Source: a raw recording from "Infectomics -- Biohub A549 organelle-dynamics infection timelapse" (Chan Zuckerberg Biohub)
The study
Live A549 human lung adenocarcinoma cells carrying fluorescent reporters were filmed over time by label-free and light-sheet fluorescence microscopy in three conditions: uninfected (well B2), dengue virus at MOI 5 (B3) and Zika virus at MOI 5 (B4), with 81 fields each.

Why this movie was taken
It is one field of the Zika well, part of a systematic collection for comparing organelle and cell dynamics between conditions; it was not chosen for what it shows and may be uneventful. Left panel: fluorescence, green = CAAX-mScarlet (plasma membrane), magenta = H2B-IFP (nucleus). Right panel: label-free phase of the same field, one plane. No channel reports which cells are infected. There are 11 frames, 120 min apart, from 5 h to 25 h after infection (taking the archive's 'hours post perturbation' as the first frame); 0.260 µm per pixel. Fluorescence is the archive's projection, which may not span the cells' whole depth, reduced in size, at gamma 0.7 with fixed contrast; the brightest parts can saturate. Bleaching, drift and focus are not corrected. Fields of one well can overlap, so they are not independent replicates.

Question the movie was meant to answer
Do cell shape, plasma membrane, nuclei, cell number or phase texture change between 5 and 25 h after Zika virus was added, and if so, how and when, compared with uninfected and dengue wells?

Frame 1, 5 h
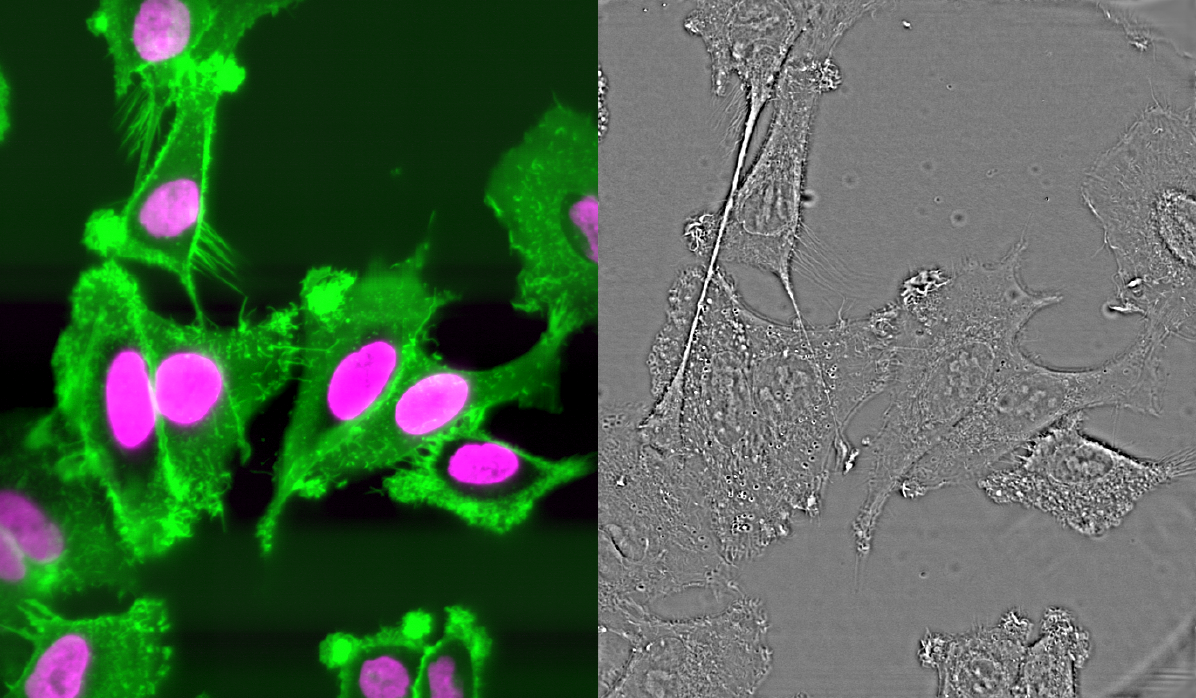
These are A549 lung epithelial cells, subconfluent and motile, that have had Zika virus in the well for about 5 h. CAAX-mScarlet, anchored by a lipid tail to the inner face of the plasma membrane, reports cell outline and protrusions; H2B-IFP, built into nucleosomes, reports chromatin. In other work, Zika enters by endocytosis, copies its RNA in remodelled ER membranes near the nucleus, and begins releasing progeny from roughly 12 to 24 h, with cell death often later. The film therefore asks whether that hidden replication alters shape, membrane, nuclei or survival. At MOI 5 most cells have probably met virus, but nothing here identifies the infected ones.

For now the cells look healthy. About a dozen have whole or partial nuclei in view; these are smooth ovals, with nucleoli discernible in phase in several and no condensed mitotic or fragmented chromatin. The cells are spread and adherent, and membrane-rich tufts at their margins are probably ruffles or clustered microvilli. Fine fibres fan from the narrow upper cell, probably retraction fibres left as its edge withdrew. Small refractile vesicles dot the cytoplasm of the central-left pair, perhaps lipid droplets or endosomes; without an earlier frame, they cannot be attributed to virus.

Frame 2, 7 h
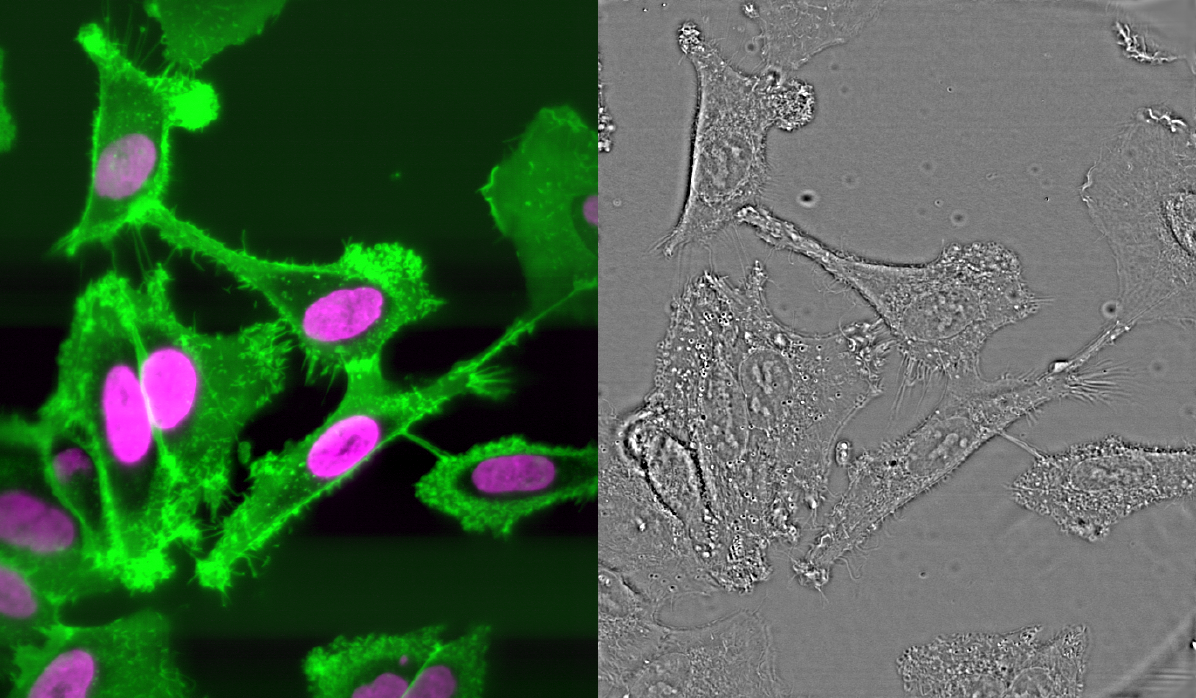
The cells are mainly migrating: they release old contacts and rebuild their shapes, which requires working actin, myosin and adhesion turnover. The two central cells that lay flank to flank have probably parted. One nucleus now sits higher, in a cell with a membrane tuft at one end and a long process at the other; its partner is drawn into a spindle still joined to it by a membrane bridge. Two hours between frames leaves these identities uncertain. A thin strand links the spindle to its right-hand neighbour, probably a tether left as their broader contact came apart. The taut refractile process beside the narrow upper cell is gone, so it was transient.

A small, dim nucleus has appeared left of the stable pair, within a strongly refractile, compact body. This could be a cell rounding up, dying or riding over its neighbours; one frame cannot say. Other nuclei remain smooth and oval, with no clear mitosis. Such remodelling is ordinary for motile A549 cells, and nothing here points specifically to Zika.

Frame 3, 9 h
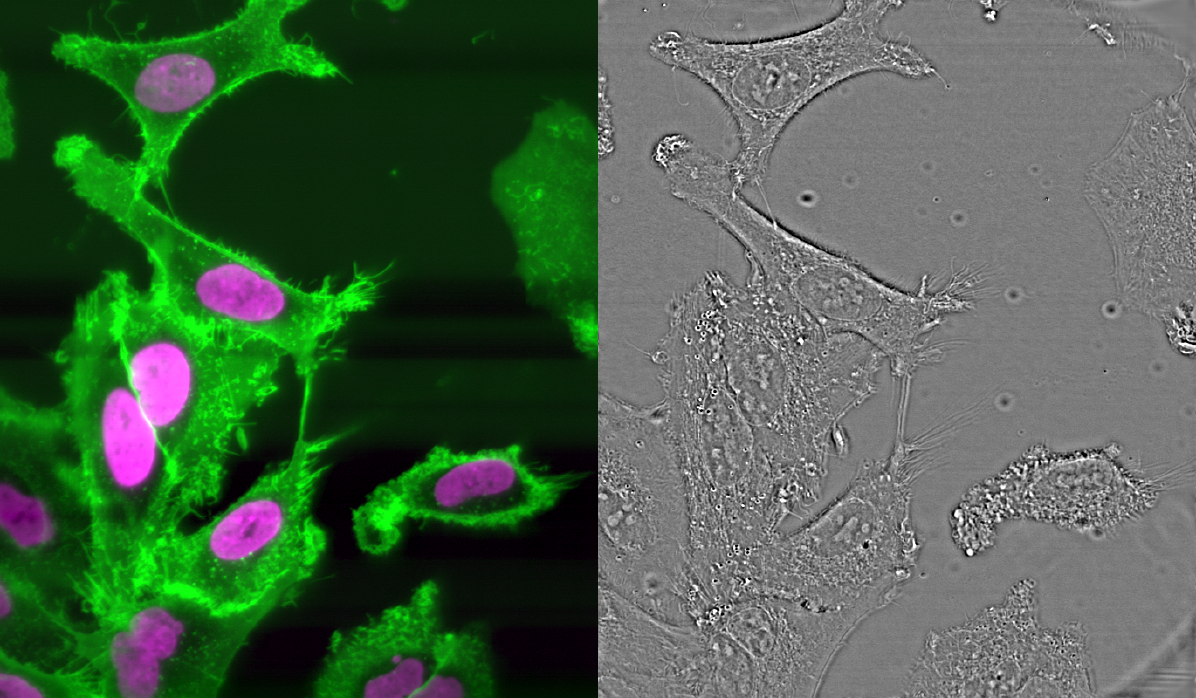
The cells keep migrating, and their broad contacts are coming apart. The central cell and the spindle below it have drawn apart, stretching their bridge into a thin strand. The spindle has withdrawn its long process, lost its tether to the right-hand neighbour and spread into a broader cell against the lower edge of the stable pair, its nucleus shifting by more than its own length. Fine fibres along the edge it probably vacated look like retraction fibres. The right-hand cell now has a curled, membrane-rich end, either a ruffle or a retracting tail. The upper cell has become three-pronged, while the stable pair keeps its shared border as its nuclei slide along it.

The compact refractile body is no longer evident and flatter cells occupy that area. With no obvious debris, death there is less likely, though it could have detached. A lobed nucleus has appeared at the lower left; it may be one irregular nucleus or two overlapping. Nothing yet indicates a cytopathic effect, which does not exclude Zika replication.

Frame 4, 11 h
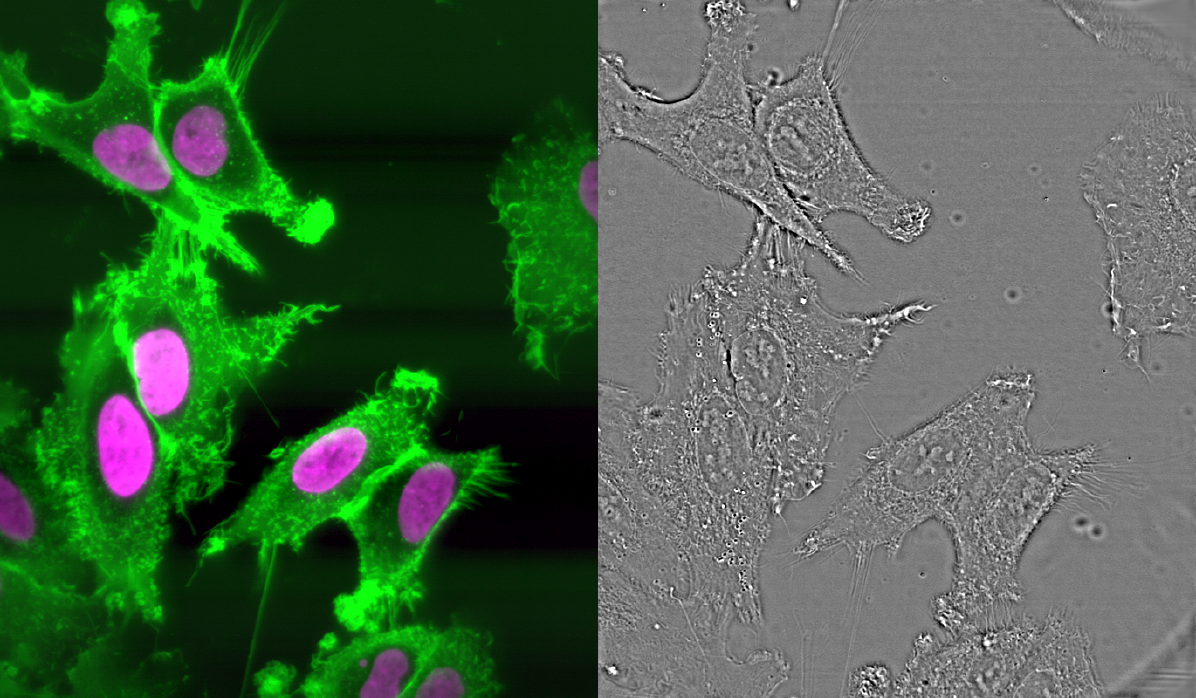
The cells are still migrating and swapping neighbours, so adhesion turnover and contractility remain intact at 11 h. The central cell has left the stable pair and probably joined the upper cell. Its former strand to the spindle is gone, and a tapered tail points back the way it likely came, although the two upper nuclei could be matched the other way. The former spindle has also pulled off the pair, trailing fine retraction fibres, and now presses against the right-hand cell. CAAX-mScarlet is strong along their border, as expected where two membranes abut or overlap.

One cell of the stable pair has extended a pointed process toward the space the central cell vacated, perhaps because contact no longer restrains it there. The pair itself stays together. The lobed lower-left nucleus is no longer visible; it may have moved out of view, and its nature remains unresolved. The remaining nuclei are smooth, without evident mitosis or fragmentation, so there is still no recognisable cytopathic effect.

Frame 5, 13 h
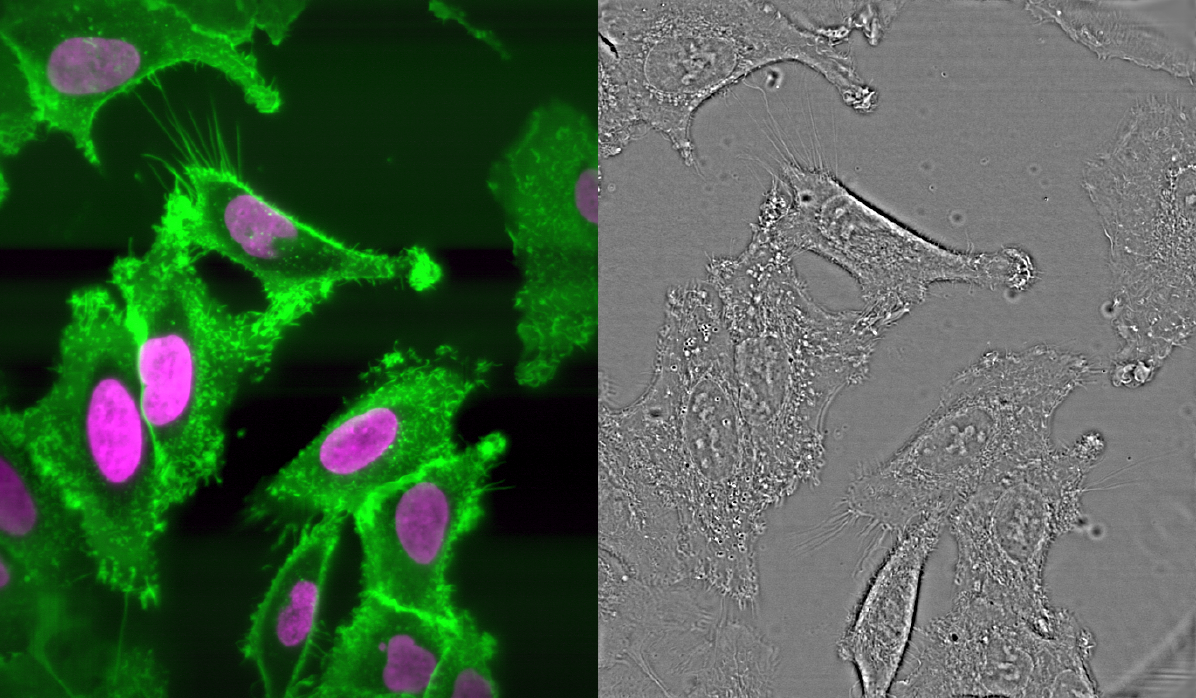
The cells keep swapping neighbours: the two upper cells joined at 11 h have separated. One has probably withdrawn up and left. The other, matched by its membrane-rich tip, has moved toward the stable pair, leaving a fan of retraction fibres behind it. That tip leads the movement, so here it is more likely a ruffling front than a retracting tail. The cell now meets the right-hand member of the pair at two places around an open gap, one probably formed with the pointed process seen earlier.

The travelling cell's nucleus has gained a notch about 3 µm deep, with CAAX-mScarlet puncta nearby, probably endosomes or other internal membranes. In other work Zika replication vesicles cluster on one side of the nucleus in A549 cells (PMC13288479), where they might press on it, but cytoskeletal or centrosomal forces during migration could do the same.

The former spindle has broadened its pointed end into a wide, ruffled margin. A narrow, refractile cell has squeezed in below, probably from out of view. I see no clear mitosis or death.

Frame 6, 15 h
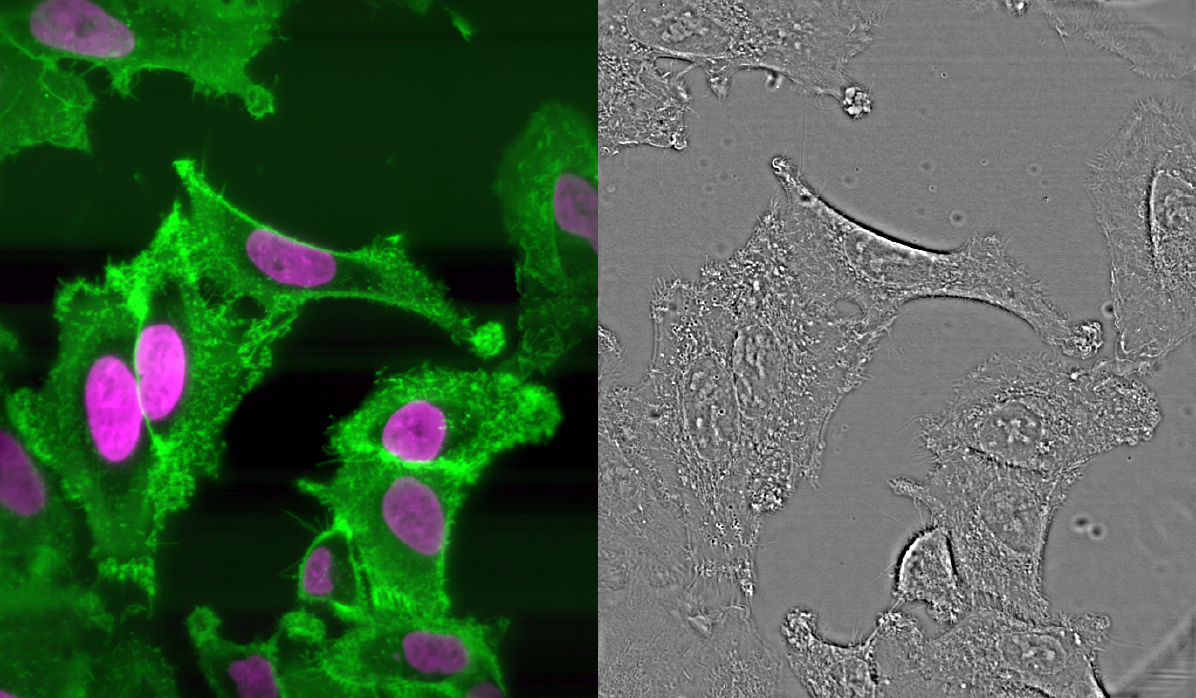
The travelling cell's nucleus has lost its notch and is again a smooth oval. An indentation that reverses within 2 h fits passing cytoskeletal or centrosomal pressure better than a growing viral factory, though a different nuclear orientation could also hide it. The cell keeps advancing behind its membrane-rich tip. Its retraction fibres have largely given way to one tapered tail, and its concave edges suggest actomyosin tension between anchored ends. Its contact with the right-hand pair member has widened, leaving only small openings where the large gap was.

The former spindle has followed its new ruffled front: it has pulled in its pointed rear, carried its now rounder nucleus forward, and extended a broad lobe to the edge of the far-right cell. CAAX-mScarlet remains strong where it abuts the cell below. The narrow refractile cell has shortened into a compact wedge between neighbours; its nucleus is intact, so squeezing or partial detachment is likelier than death. Migration and nuclear integrity persist at 15 h, with no recognisable cytopathic effect.

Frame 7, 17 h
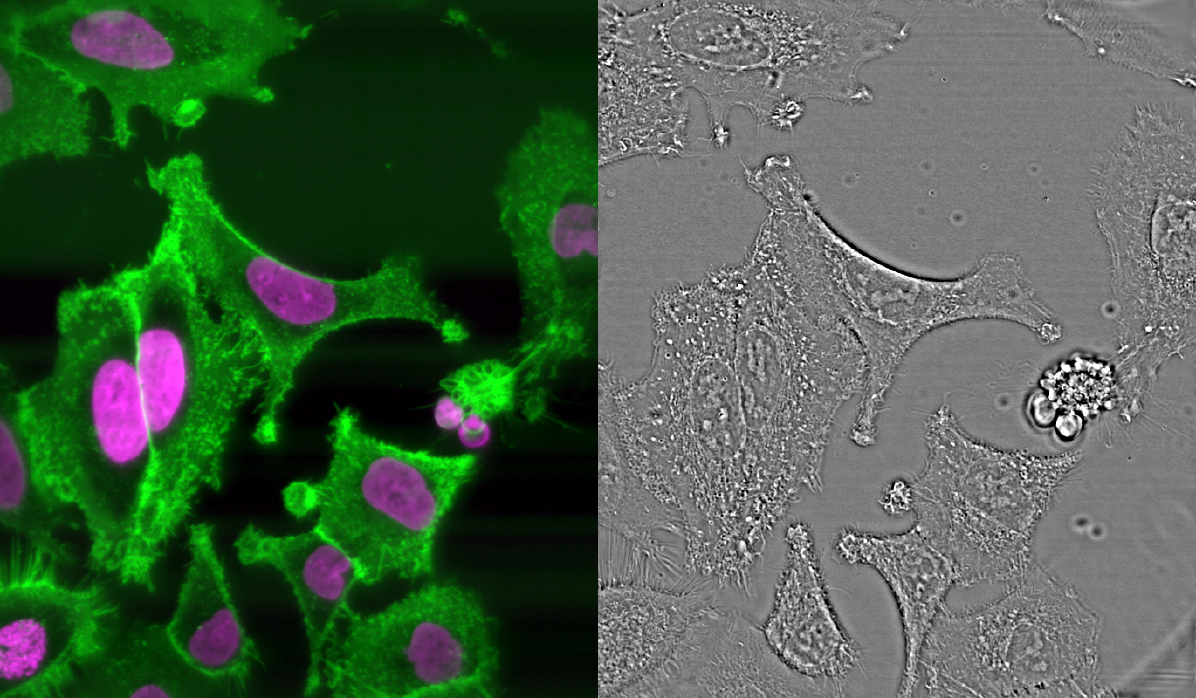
One cell has died by what looks like apoptosis, the first clear death in this field. It is probably the former spindle, which was spread and ruffling at 15 h with an intact nucleus. That nucleus is missing, and near its advancing lobe lies a refractile cluster of CAAX-mScarlet-lined blebs beside two round H2B bodies, one ring-like. In apoptosis generally, caspases drive actomyosin blebbing and chromatin collapse and fragmentation, consistent with this. A floating dead cell landing here is less likely. Zika can trigger apoptosis, but in other A549 work RIG-I signalling largely protected wild-type cells at low virus dose (PMC7349056), and one unmarked cell cannot separate infection from background or light-induced death.

The cell below has spread toward the vacated space, and the compact wedge has probably respread into a forked, adherent cell, supporting squeezing rather than death; its nucleus now has a notch. The travelling cell has extended a second, downward process. At the lower left, a nucleus has coarse, bright chromatin foci, possibly prophase or early abnormal condensation; the next frame may tell.

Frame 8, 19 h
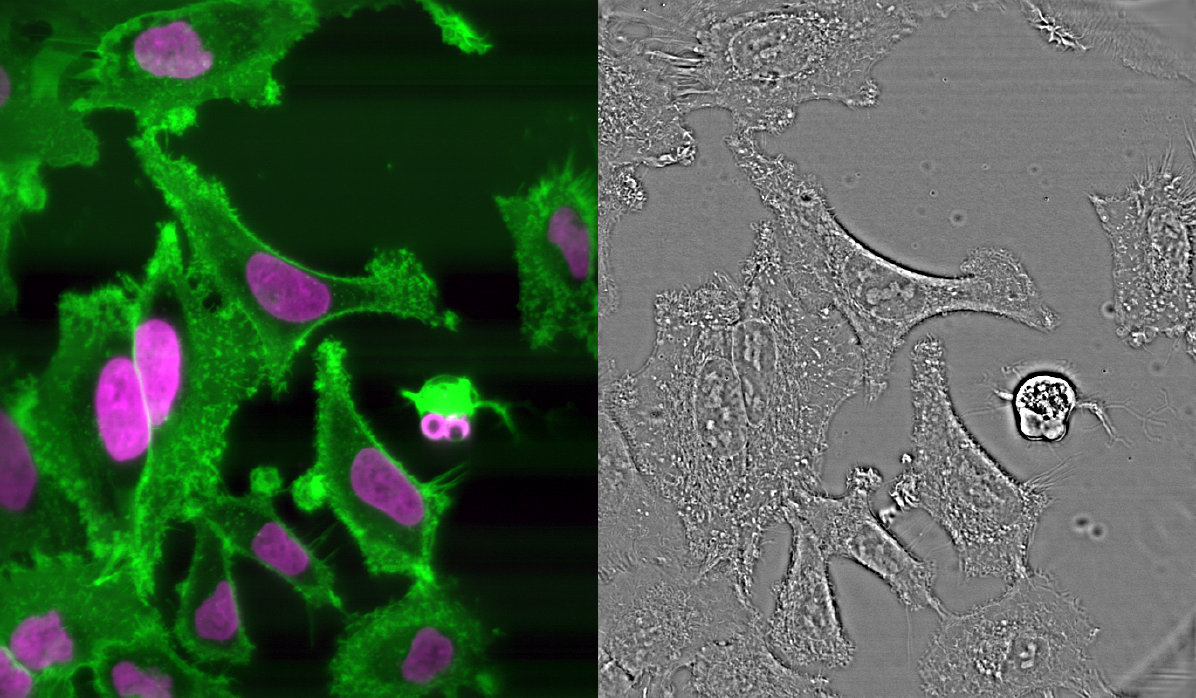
The dying cell has passed from blebbing to a late, compact stage, strengthening the apoptosis reading. Its blebs have drawn into a rounded, vacuolated, highly refractile body with intense CAAX-mScarlet, partly from membrane folding into a smaller volume. Both H2B bodies are now hollow rings, as when apoptotic chromatin condenses against the nuclear rim. Branched fibres still anchor it, so it probably died in place. Its cause remains unknown.

Around it, the survivors keep migrating. The cell below has elongated toward the travelling cell, leaving retraction fibres on its opposite flank. The forked cell has pulled away from it and reached the stable pair; its nucleus has lost its notch, a second reversible indentation that favours mechanical deformation. The uppermost cell's nucleus has shrunk in outline and gained an indentation of about 1.3 µm, so far without an obvious change in the surrounding cytoplasm.

At the lower left, two nuclei now flank a sharp membrane line where one had coarse chromatin. One is still irregular, and both carry similar H2B levels, well above those of nearby nuclei, as expected of daughters soon after mitosis. This supports prophase over abnormal condensation, although the division itself was not caught. A single death beside active cells is not a field-wide cytopathic effect.

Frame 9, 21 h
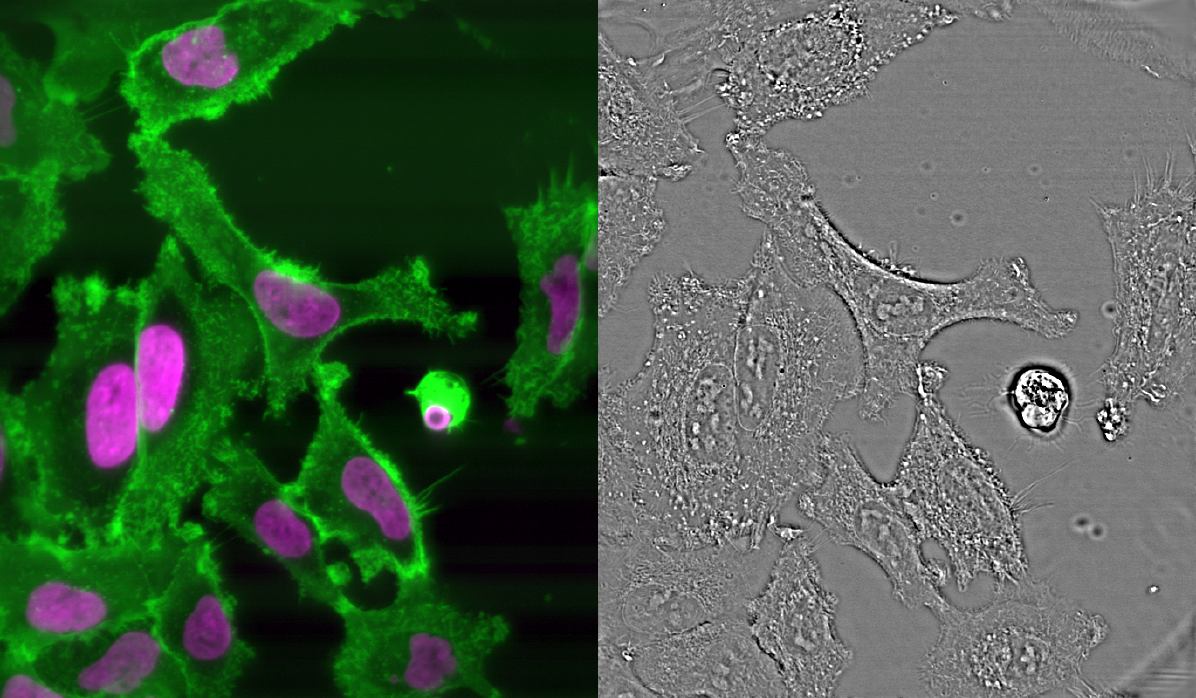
The apoptotic cell is losing attachments: its thick branched fibres have gone, although fine fibres still radiate from the compact vacuolated body, and only one H2B ring remains distinct. The second body has probably fragmented or been shed. A small refractile cluster with faint H2B signal has appeared at the lower tip of the far-right cell; it could be an apoptotic fragment, but its origin is unseen.

The neighbours are still rebuilding contacts. The elongated cell now meets the travelling cell, which has extended another downward process and gathered ruffled membrane over its nucleus. The forked cell has rejoined the elongated one, so their separation at 19 h was temporary. The probable daughters at the lower left have smooth nuclei and lie further apart.

The uppermost cell has narrowed, and refractile granules stand out around its nucleus, whose notch has persisted and deepened slightly to about 1.6 µm. The elongated cell is also coarser in phase, and its nucleus has become bean-shaped, indented on its cytoplasm-rich side. Thickening on retraction, vesicle accumulation or an enlarging perinuclear compartment could explain these changes; infection-related stress is possible but unmarked. A second death is not evident, nor a field-wide cytopathic effect.

